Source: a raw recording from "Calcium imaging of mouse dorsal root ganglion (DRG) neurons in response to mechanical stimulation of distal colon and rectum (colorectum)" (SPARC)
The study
The authors image whole DRGs still connected to the colorectum, ex vivo in warm Krebs solution, to characterise how colorectal sensory neurons respond to mechanical and chemical stimuli and where they lie in thoracolumbar and lumbosacral ganglia. VGLUT2-Cre x Ai95D mice express GCaMP6f (brighter when calcium rises) in VGLUT2 neurons.

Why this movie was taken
It is one of many routine recordings across mice, ganglia and stimuli, not chosen for its content. It shows the L6 DRG of a female, 15.7 weeks, saline group. The stimulus, inferred from the file name, is probably graded colorectal distension (15 to 60 mmHg); onset times are not recorded. Only a small share of the neurons serve the colon. Widefield; 175 frames, 0 to about 35 s (timing inferred from this mouse's other recordings), one in 12 of 2100 kept, so brief events can be missed. Scale unknown. Top: fluorescence, reduced in size. Bottom: same field aligned, each spot's rise over baseline relative to its surroundings (black none, white 5%), lightly smoothed; it hides field-wide changes, and movement, focus shifts, debris or dust can light it up.

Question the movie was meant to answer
Do any neurons in this ganglion change calcium during the recording, and if so which, when and for how long?

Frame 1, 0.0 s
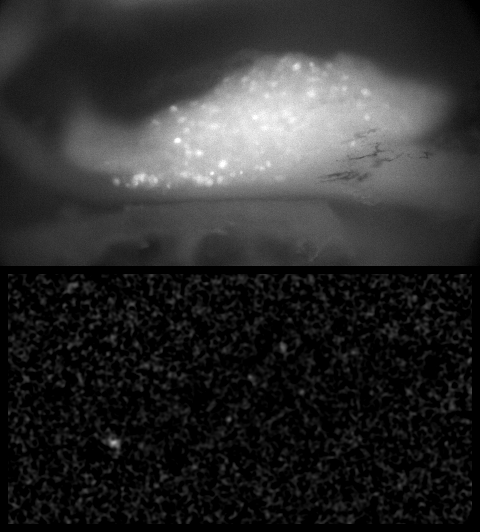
The L6 ganglion houses the cell bodies of pseudounipolar sensory neurons, each sending one axon branch to a peripheral target and another toward the spinal cord. For the few that serve the colorectum, stretch of the gut wall normally opens mechanosensitive channels in their endings. If the resulting spikes invade the soma, voltage-gated channels admit calcium, and GCaMP6f brightens within a fraction of a second and fades more slowly as calcium is cleared. The probable distension would test which somata are recruited, and whether they fire briefly or throughout the stretch.

The neurons now look mostly quiet. Round VGLUT2 somata stand out across the ganglion and crowd along its lower margin, above diffuse light from deeper, out-of-focus cells and axons; the tissue tapers at both ends, probably into nerve or root. Their steady brightness mixes indicator level, resting calcium and focal depth, so a bright soma is not necessarily firing. Dark branching cells on the surface are probably melanocytes.

One exception lies at the tapered end of the marginal row, where a compact rise over baseline sits beside the outermost visible soma, about one cell width from its centre. A dimmer neighbour may therefore already hold raised calcium, from spontaneous or earlier firing, but its irregular outline also allows slight tissue movement. Fainter spots barely exceed noise.

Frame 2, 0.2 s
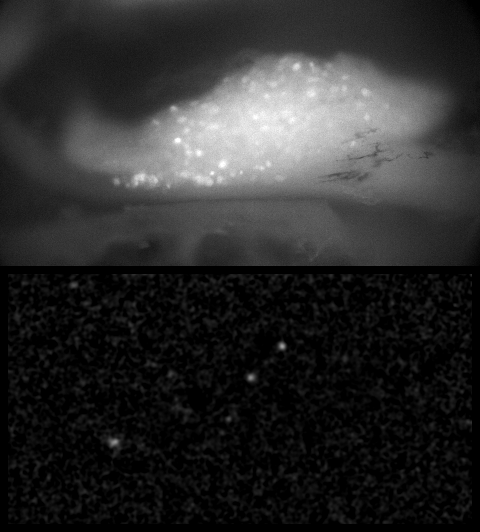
Two neurons in the middle of the ganglion now probably hold calcium slightly above their baseline. Two of the faint spots I dismissed as near noise have persisted and sharpened into compact, soma-sized rises. One lies on or very near a visible VGLUT2 soma, while the other has no obvious bright partner and may be a dim or deeper cell. A few spikes invading a soma could raise GCaMP6f this quickly, but the rises are only a few percent and cannot be picked out by eye in the fluorescence itself. Because both spots were already faintly present, these cells may instead be recovering from earlier firing; the map's lower noise also makes them clearer.

The marginal neuron's rise has dropped by about a fifth, as expected if it is clearing a load admitted before the recording began. The tissue has not measurably shifted, which makes movement a poor explanation. A faint spot beyond the ganglion is probably not neuronal. The other somata stay quiet, and nothing yet ties this sparse activity to distension.

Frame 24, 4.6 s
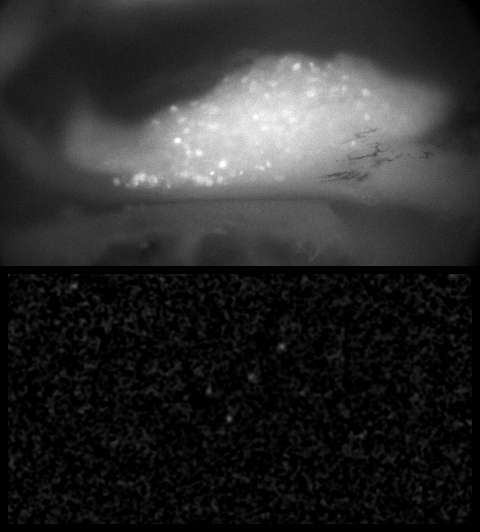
A few neurons are probably firing in brief, unsynchronised bursts, while the rest of the ganglion stays quiet. The marginal neuron's rise faded over about 1.4 s, jumped back to a peak near 2.6 s and was down to about a third by 3.8 s. That abrupt return and gradual fade fit spikes admitting calcium that the soma then clears. The tissue stayed still throughout, so small shifts do not explain it.

A neuron on the marginal side of the mid-ganglion switched on near 1.6 s, stayed high from 2.4 to about 3.4 s and has now gone dark, which suggests several spikes summing. Its close neighbour peaks and dips roughly every 0.9 s, perhaps one or a few spikes at a time. GCaMP6f in this type of preparation can resolve single spikes (PMC6513768). Of the two earlier mid-ganglion cells, one fell quickly and is faintly back, while the other, in the upper mid-ganglion, fluctuates but never clears. A dim cell nearer the margin does the same, perhaps through repeated low-rate firing.

Such staggered timing looks more like spontaneous activity than a common distension onset, which would probably recruit colonic afferents more nearly together.

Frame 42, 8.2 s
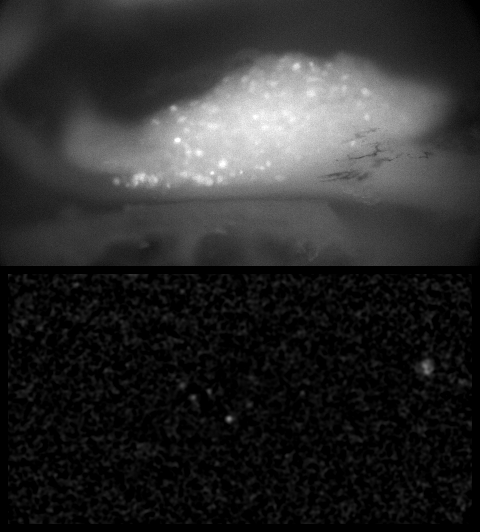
Different neurons are still raising calcium on separate schedules, but one long episode has ended. The upper mid-ganglion cell that never cleared peaked once more near 5.8 s, then sank steadily and is now faint. Its roughly 6 s of raised, fluctuating calcium fits repeated spiking that stopped, leaving pumps to clear the soma. A neighbour deeper in the ganglion rose from about 5.4 s, stayed raised until about 8 s with one dip, and has faded. Two adjacent cells in the opposite half rose together at 6.4 s; one cleared within a second, the other lasted to about 8 s. A persistent cell nearer the margin dipped, then rebounded.

The largest new rise lies in the blurred tapered end, beyond the melanocytes. It built up from 6.2 to 7.6 s and persists in place. It is broader than a soma and has no sharp partner, so it could be a deep, out-of-focus neuron. The other somata kept their sharpness, which argues against a general focus shift.

The whole ganglion moved by a small fraction of a soma near 5.4 s and has stayed there. A gentle first distension could do this, but no shared calcium response accompanies it.

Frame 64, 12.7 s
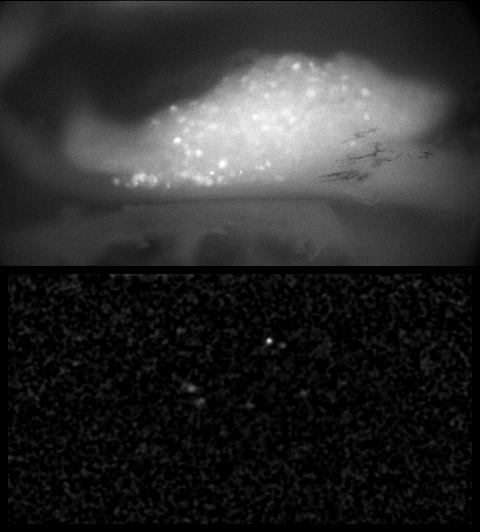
Two adjacent neurons near the upper margin have just loaded calcium together, as the ganglion shifted again near 12.0 s. The upper-margin neuron held only a slight rise from 11.3 s, then climbed steeply from 12.1 to 12.7 s. Its neighbour, the upper mid-ganglion cell that was active at the start, rose with it, peaked at 12.3 s and is already fading. The shift is much smaller than a soma, and static bright somata show no such change, so these are probably calcium signals. A second distension step could have recruited both.

Before this, activity had thinned. The deeper cell toward the melanocytes fired again, weakly near 9.1 s, then strongly between 10.5 and 11.3 s, and is now fading. The near-marginal cell had faded by 9.7 s, when almost no compact rises remained. Two cells across the mid-ganglion flickered from about 10.1 s and are now modestly raised.

The broad rise in the tapered end held until about 10.7 s and then faded in place. The first small tissue shift had reversed at much the same time, which allows either a deep neuron released from stretch or a movement effect.

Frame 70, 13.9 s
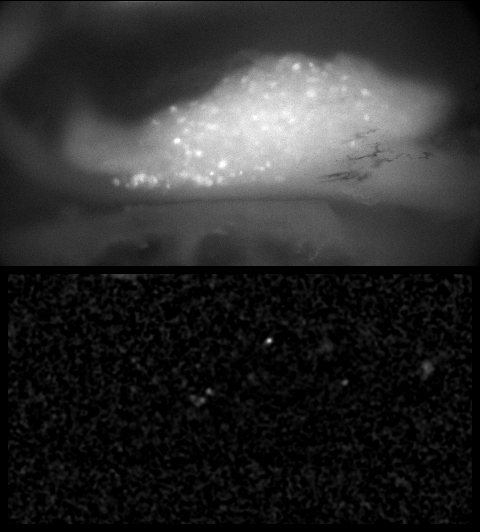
The neuron near the upper margin is probably still spiking. Its compact rise has held almost unchanged since 12.7 s, whereas a single short burst should be fading as pumps clear calcium, although a large load clearing slowly could look similar. Its weak neighbour faded within about 0.4 s.

Around it, the turnover continues. A small cell just above the melanocytes came on at 12.9 s, held for nearly a second and is starting to weaken. Of the two modestly raised mid-ganglion spots, one was gone by 13.3 s, while the other persists but has become irregular. Beside it a compact rise has grown since 13.5 s, on or near a visible soma. That cell may be newly firing, but such close, changing patches could also come from tissue shift.

The broad rise in the tapered end began returning at 13.3 s, with a fainter diffuse patch near the upper margin soon after. Their near-simultaneous appearance and lack of sharp somata tilt me toward movement or focus change, without excluding deep neurons.

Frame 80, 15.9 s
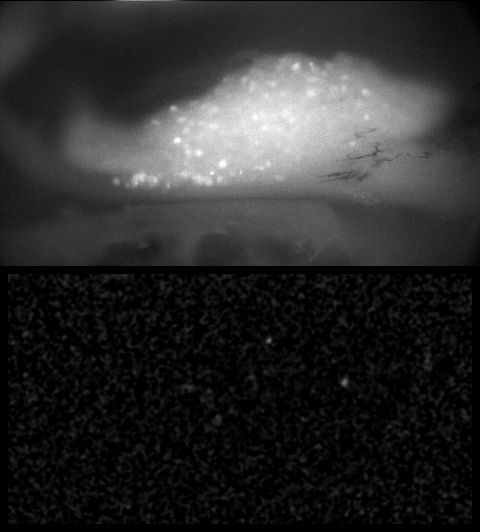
Two neurons are now following opposite courses, while most of the other activity has subsided. The neuron near the upper margin held its rise with only a slow sag until 15.5 s and has now dimmed sharply; nearly 3 s at that level fits repeated spiking that has probably slowed. It dims while the ganglion is still displaced, so its firing may be adapting if that displacement marks a distension. The small cell just above the melanocytes dipped near 14.1 s without switching off and has just brightened, probably because new spikes added calcium.

In the mid-ganglion cluster, a third spot appeared at 14.3 s beside the other two. The one at a visible soma faded by 14.9 s, but the other two lasted until 15.5 s and then fell together, nearly vanishing within about 0.6 s. Separate onsets suggest several neurons, yet such a joint loss makes tissue shift a real alternative for part of the cluster. Two other cells rose briefly and faded, one peaking near 14.9 s, the other near 15.5 s.

The tapered end's broad rise waned gradually from 15.3 s, leaving its origin unresolved.

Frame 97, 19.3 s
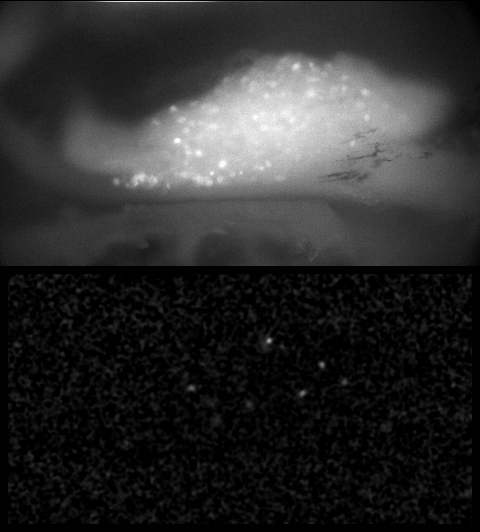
The paired neurons near the upper margin have loaded calcium together again, just as the ganglion was displaced once more. The tissue slipped back near 16.9 s. The upper-margin neuron, which had rebounded to 16.7 s, then lost most of its rise by 18.3 s. At 18.5 s the displacement returned, and within about half a second both it and its upper mid-ganglion neighbour climbed. The neighbour peaked at 18.9 s and is fading, while the first neuron stays strong. A third, weaker cell at the upper rim toward the melanocytes rose with them. This repeats the pairing seen near 12 s and suggests they are driven by repeated gut distension, one at its onset and the other for longer.

Other neurons keep separate schedules. The small cell above the melanocytes lost its rise by 17.9 s and is back. Between it and the upper-margin neuron, a cell fires in repeated short jumps, each lost within about a second. A deeper neuron has held its rise since about 17.9 s, beginning before the displacement returned. Toward the marginal row, a cell on or near visible somata rose abruptly at 17.5 s, faded within a second and is modestly back.

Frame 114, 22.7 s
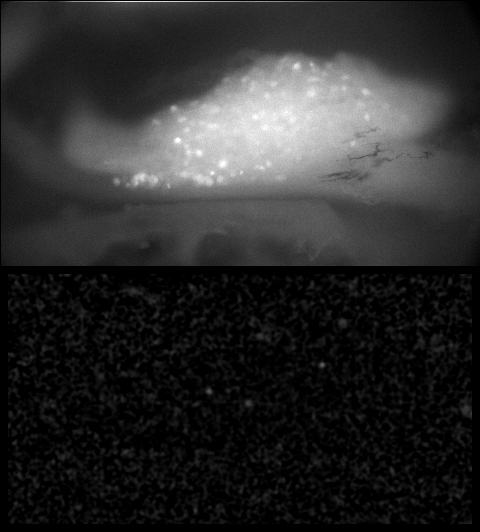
The deeper neuron has ended the clearest maintained episode of this interval, while its neighbours fire intermittently. Its rise, held since about 17.9 s, peaked near 20.9 s, was almost gone by 21.5 s and then disappeared. About 3 s of raised calcium fits repeated spiking that stopped, letting pumps clear the soma. The small cell above the melanocytes brightened at 19.9 s, fluctuated until 22.1 s and has now faded. The neuron near the upper margin sank by 20.5 s, returned near 21.5 s at about two thirds of its last peak and is nearly dark again. The ganglion stayed displaced throughout, so if the gut was held stretched, this neuron answered with separate bursts rather than one held response.

The neuron between those two almost vanished at 19.9 and 20.9 s, recovering each time, and remains modestly raised. GCaMP6f in these somata can follow single spikes up to about 4 Hz (PMC6513768), so swings lasting under a second fit sparse repeated spiking.

A diffuse rise past the melanocytes' far tip since 20.9 s has no visible soma and is probably movement. The staggered endings show that most active cells here follow their own schedules.

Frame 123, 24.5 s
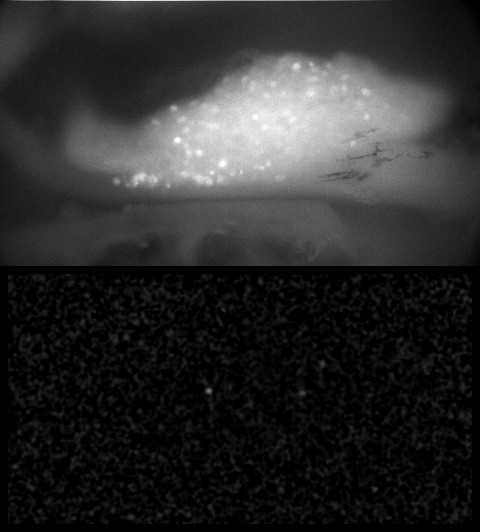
One neuron, in the half of the ganglion away from the melanocytes, is probably still loading calcium while the others lapse. Its compact rise flickered low at 22.9 s, recovered by 23.3 s and is now the strongest in the ganglion, as if renewed spikes were admitting calcium faster than pumps clear it. A blurrier patch beside it appeared around 23.3 s and was gone by 24.5 s. That could be a deeper neighbour firing briefly, but a slight tissue shift could reshape the pair in the same way.

A mid-ganglion cell took the opposite course, peaking near 23.3 s, then fading until it disappeared, which fits a short burst followed by clearance. The neuron between the upper margin and the melanocytes dipped near 23.5 s, rebounded by 24.1 s and has dimmed again, continuing its sparse repeated firing.

The ganglion slipped back at about 23.5 s, after roughly 5 s of displacement. The diffuse rise past the melanocytes' far tip went with it, which supports movement as its cause. The paired neurons near the upper margin are silent now that the tissue has returned, as expected if stretch was driving them.

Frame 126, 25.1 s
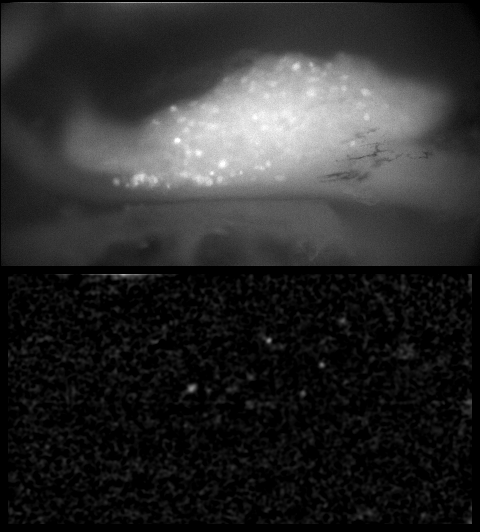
Several neurons have switched on together as the ganglion begins a new and larger displacement. Between 24.7 and 25.1 s the upper-margin neuron went from silent to a strong rise. Its upper mid-ganglion neighbour, the cell at the upper rim, a mid-ganglion cell and the neuron between the upper margin and the melanocytes all brightened too. The first two have now risen together at each of the last three displacement onsets, which fits afferents excited by repeated gut distension. The others have also fired at other times, so some may have coincided by chance.

In the half away from the melanocytes, the neuron that was loading calcium held its rise at 24.7 s, then weakened and has nearly vanished, so its firing was ending. A second neuron close to it grew from 24.7 s into the strongest rise in the ganglion by 25.1 s. It lies at the site of the marginal-side mid-ganglion cell that has flashed repeatedly, rather than at the blurry patch of a moment ago.

The shift is smaller than the gap between that pair, and the somata stay sharp, so neither movement nor refocusing would simply carry signal from one cell to the other.

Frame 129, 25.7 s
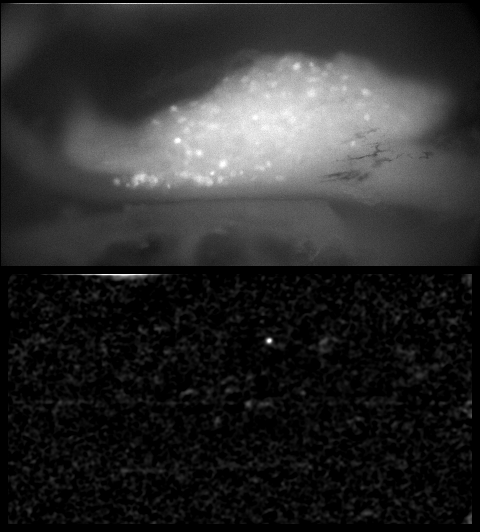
The upper-margin neuron is now probably firing its strongest burst, and it gives the most convincing single-cell calcium signal so far. This is the same cell that was raised from 12.1 and again from 18.5 s. Its rise climbed from nothing at 24.7 s to the map's 5% ceiling by 25.5 s, so further loading could go unseen. Spikes arriving faster than the soma clears calcium would produce this climb. The signal stays round, compact and in place while the ganglion is displaced, which argues against movement as its main cause.

Its upper mid-ganglion neighbour peaked at 25.3 s and is already fading. As at the two earlier displacement onsets, one cell responds briefly and the other for longer, the behaviour expected of rapidly and slowly adapting afferents.

In the half away from the melanocytes, the second neuron of the close pair faded by 25.7 s, and curved patches formed around it, so later signals there are harder to trust. The neuron between the upper margin and the melanocytes had also dimmed by 25.7 s. If the displacement marks a stronger distension, the larger response of the upper-margin neuron would fit, but the pressure is not recorded.

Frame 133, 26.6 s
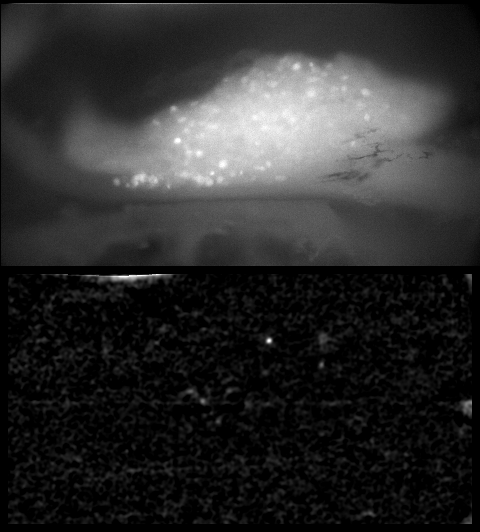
The upper-margin neuron is probably still spiking. Its round, fixed rise stayed strong from 25.7 to 26.6 s, with a slight dimming, so this signal has now lasted over a second since its climb. Repeated spikes that balance calcium removal would hold it there, although a large load clearing slowly could look similar, and clipping at the map's ceiling may hide some changes.

Farther toward the melanocytes, the neuron that has been firing intermittently there rose again by 26.1 s and stays modestly raised. In the half away from the melanocytes, another compact spot grew from 26.1 s near visible somata. That one is less secure, because it abuts a curved rise that briefly formed a ring around a dark centre. The ring is wider than most somata here and another arc lies nearby, a pattern better explained by dust on the optics, unmasked as the tissue is displaced, than by calcium.

Most other somata stay quiet while the displacement lasts. If the gut is being stretched, the maintained response belongs to very few cells, as expected when only a few percent of VGLUT2 neurons reach the colorectum (3.3% by tracing, PMC6513768).

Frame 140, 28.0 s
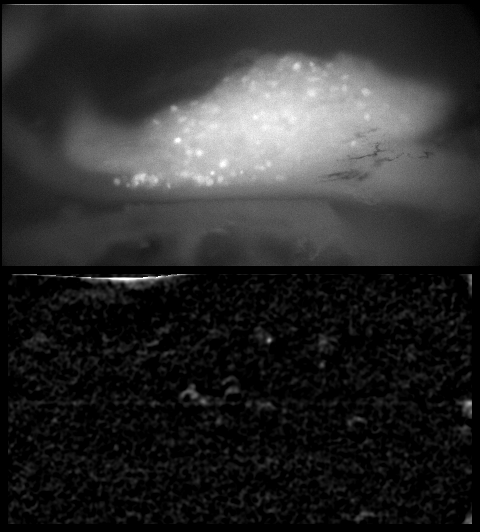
The upper-margin neuron is probably slowing or ending its burst and clearing calcium while the ganglion is still displaced. Its rise stayed strong and compact until about 27.4 s, then dimmed without leaving its place, and about half remains at 28.0 s. A climb within about half a second, roughly two seconds near the top and a slower decline fit repeated spiking, followed by pumps removing calcium faster than it enters. The displacement has grown slightly rather than reversed, so if it reflects a held distension, the neuron's firing is adapting. A faint diffuse patch beside it since 27.0 s means slight movement could add to the dimming.

The neuron toward the melanocytes weakened near 27.4 s but did not switch off, and it is raised again at 28.0 s, so its intermittent firing continues. A deeper cell near it flashed briefly around 27.1 s. In the half away from the melanocytes, the compact spot is now hard to separate from the adjoining arcs, which have strengthened. Similar arcs persist nearby, and another appeared by the melanocytes, so unmasked dust explains this group better than newly firing neurons.

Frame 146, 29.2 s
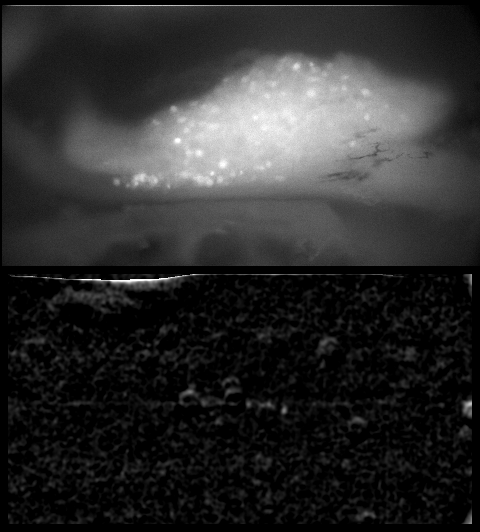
The upper-margin neuron has almost finished clearing its calcium load. Its compact rise weakened further by 28.4 s, was small by 28.8 s and is now lost among the noise. From onset near 25 s, the episode lasted roughly 3 to 4 s, with a rapid climb and a slower fall in place. That fits a spike burst that stopped, leaving pumps and calcium buffering to return the soma to rest, even though the ganglion remains displaced.

A new neuron is probably firing in the lower mid-ganglion. Its compact rise appeared by about 28.4 s and has grown into the strongest soma-sized signal. It lies close to a faint line crossing the whole field, probably a sensor seam exposed by alignment. It is rounder and brighter than the patches along that line and sits slightly to one side of it, so a cell is the better reading. No bright partner marks it, so it may be a dim or deep neuron.

The crescents persist and all arch the same way, as expected of dust on the optics unmasked by the tissue shift. The remaining somata look mostly quiet.

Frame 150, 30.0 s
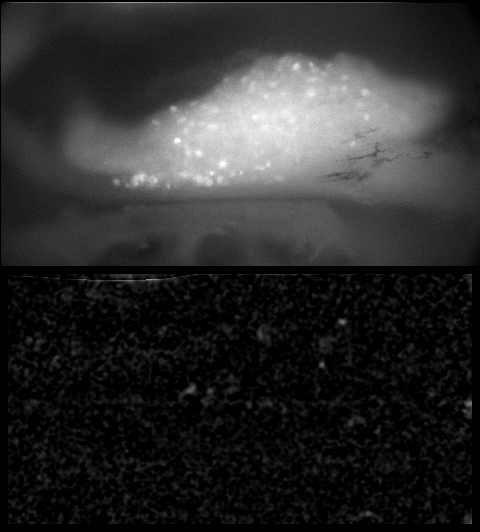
The ganglion is returning toward its earlier position, and most of its neurons are quiet. Between 29.8 and 30.0 s the strong alignment border collapsed and the crescents faded together, which supports fixed dust revealed by tissue displacement. The displacement that began at about 24.9 s has therefore mostly reversed after roughly 5 s, much as the two before it did. Three such episodes, each near 5 s and following one another about 6.5 s apart, are hard to explain by bath flow or spontaneous contraction. They match the 5 s distension steps used in this preparation (PMC6513768), so the gut has probably just been released.

Two small neurons are raised. The cell at the upper rim appeared faintly at 29.2 s and strengthened through 30.0 s. The neuron between the upper margin and the melanocytes dipped near 29.4 s and has rebounded, continuing its intermittent firing. A third compact rise remains where one crescent faded, near visible somata, and could be a cell or residual dust.

The lower mid-ganglion neuron has dimmed to less than half but has not quite vanished, so it may be clearing calcium as the tissue moves.

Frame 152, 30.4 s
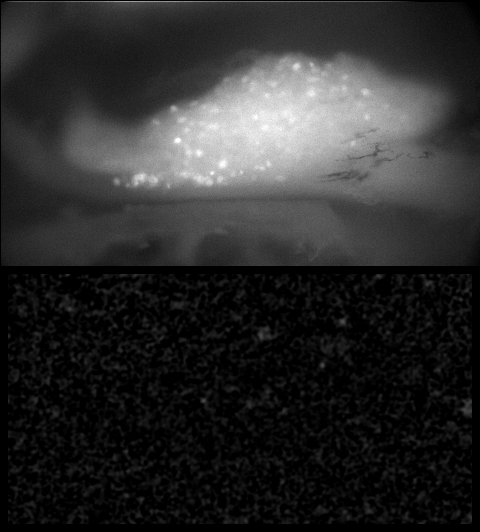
The ganglion has nearly returned to rest without any burst of firing as the tissue settles. The cell at the upper rim and the neuron between the upper margin and the melanocytes both held their compact rises at 30.2 s, then weakened together by 30.4 s without disappearing. A few spikes followed by calcium removal would fit these small, short signals, but their shared dimming as the tissue settles leaves a movement contribution plausible.

The third compact rise near visible somata shrank along with the remaining crescent and was almost gone by 30.4 s, so unmasked dust is a good explanation. A neuron has flashed at that site before the displacement, however, so a brief spike burst is not excluded. The displacement has now largely reversed.

A weak diffuse patch in the upper mid-ganglion persists without a soma-like outline and is not clearly neuronal. If this return marks release of a distension, it evokes no off-response from a group of neurons, unlike the onset near 25 s, when several cells rose together.

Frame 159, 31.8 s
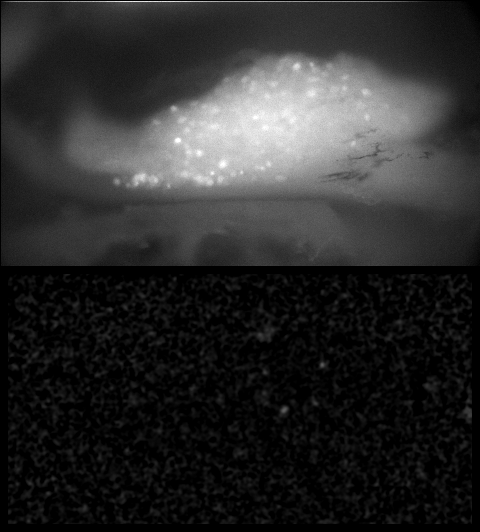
Two mid-ganglion neurons are probably firing on separate schedules now that the tissue has settled. The lower mid-ganglion neuron, which had dimmed as the ganglion returned, climbed again from 30.6 s, was strong by 31.0 s and still holds its rise, as if repeated spikes were replacing calcium as fast as pumps remove it. It occupies the same place in the tissue as before the return, while the seam and crescents have gone, which confirms a cell rather than an optical mark. No bright partner marks the spot, so it may be a dim or deeper cell. It began late in the displacement and outlasts it, so its drive is not simply the present stretch.

The neuron between the upper margin and the melanocytes rebounded sharply at 30.8 to 31.0 s, fell back and remains raised. The cell at the upper rim faded by 30.8 s, and that split weakens a shared focus change as the explanation for their joint dimming.

In the half away from the melanocytes, a spot on or near visible somata rose at 31.4 s and was fading by 31.8 s, short enough to be a few spikes. The diffuse upper patch persists without a soma outline. No shared response is evident.

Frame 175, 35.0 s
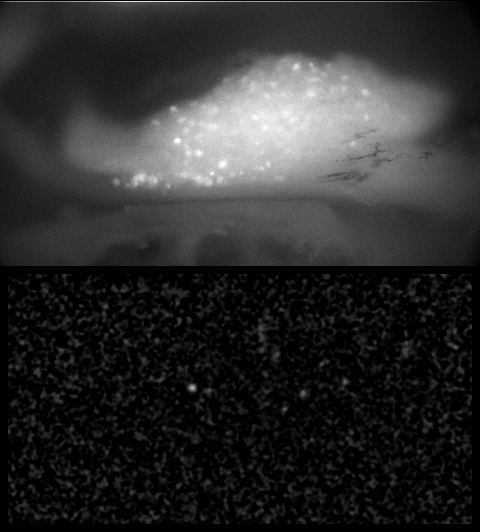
The ganglion ends the recording with a few neurons still firing in turn, although the tissue has been back near its starting place since 30 s. The lower mid-ganglion neuron held its rise in place until about 34.6 s and is now weakening. Nearly 4 s of raised calcium fits repeated spiking that is slowing. The neuron between the upper margin and the melanocytes stayed raised to 33.0 s, dipped by 33.4 s, returned at 33.8 s and swings on. A deeper neighbour rose at 32.6 to 33.8 s, faded, and is back. A cell beside the upper-margin neuron rose from 33.2 s to a peak near 34.6 s and is now fading, while the upper-margin neuron itself stays quiet.

In the half away from the melanocytes, a cell near visible somata appeared at 34.0 s and is now the strongest, perhaps from new spikes, though this last map is noisier and nothing follows to confirm it.

Overall, scattered neurons show small calcium rises lasting from under a second to several seconds. Most look like ongoing firing. The pair near the upper margin rose together at each of the last three displacement onsets and are the best candidates for afferents driven by colorectal distension, though without recorded pressures this remains probable.

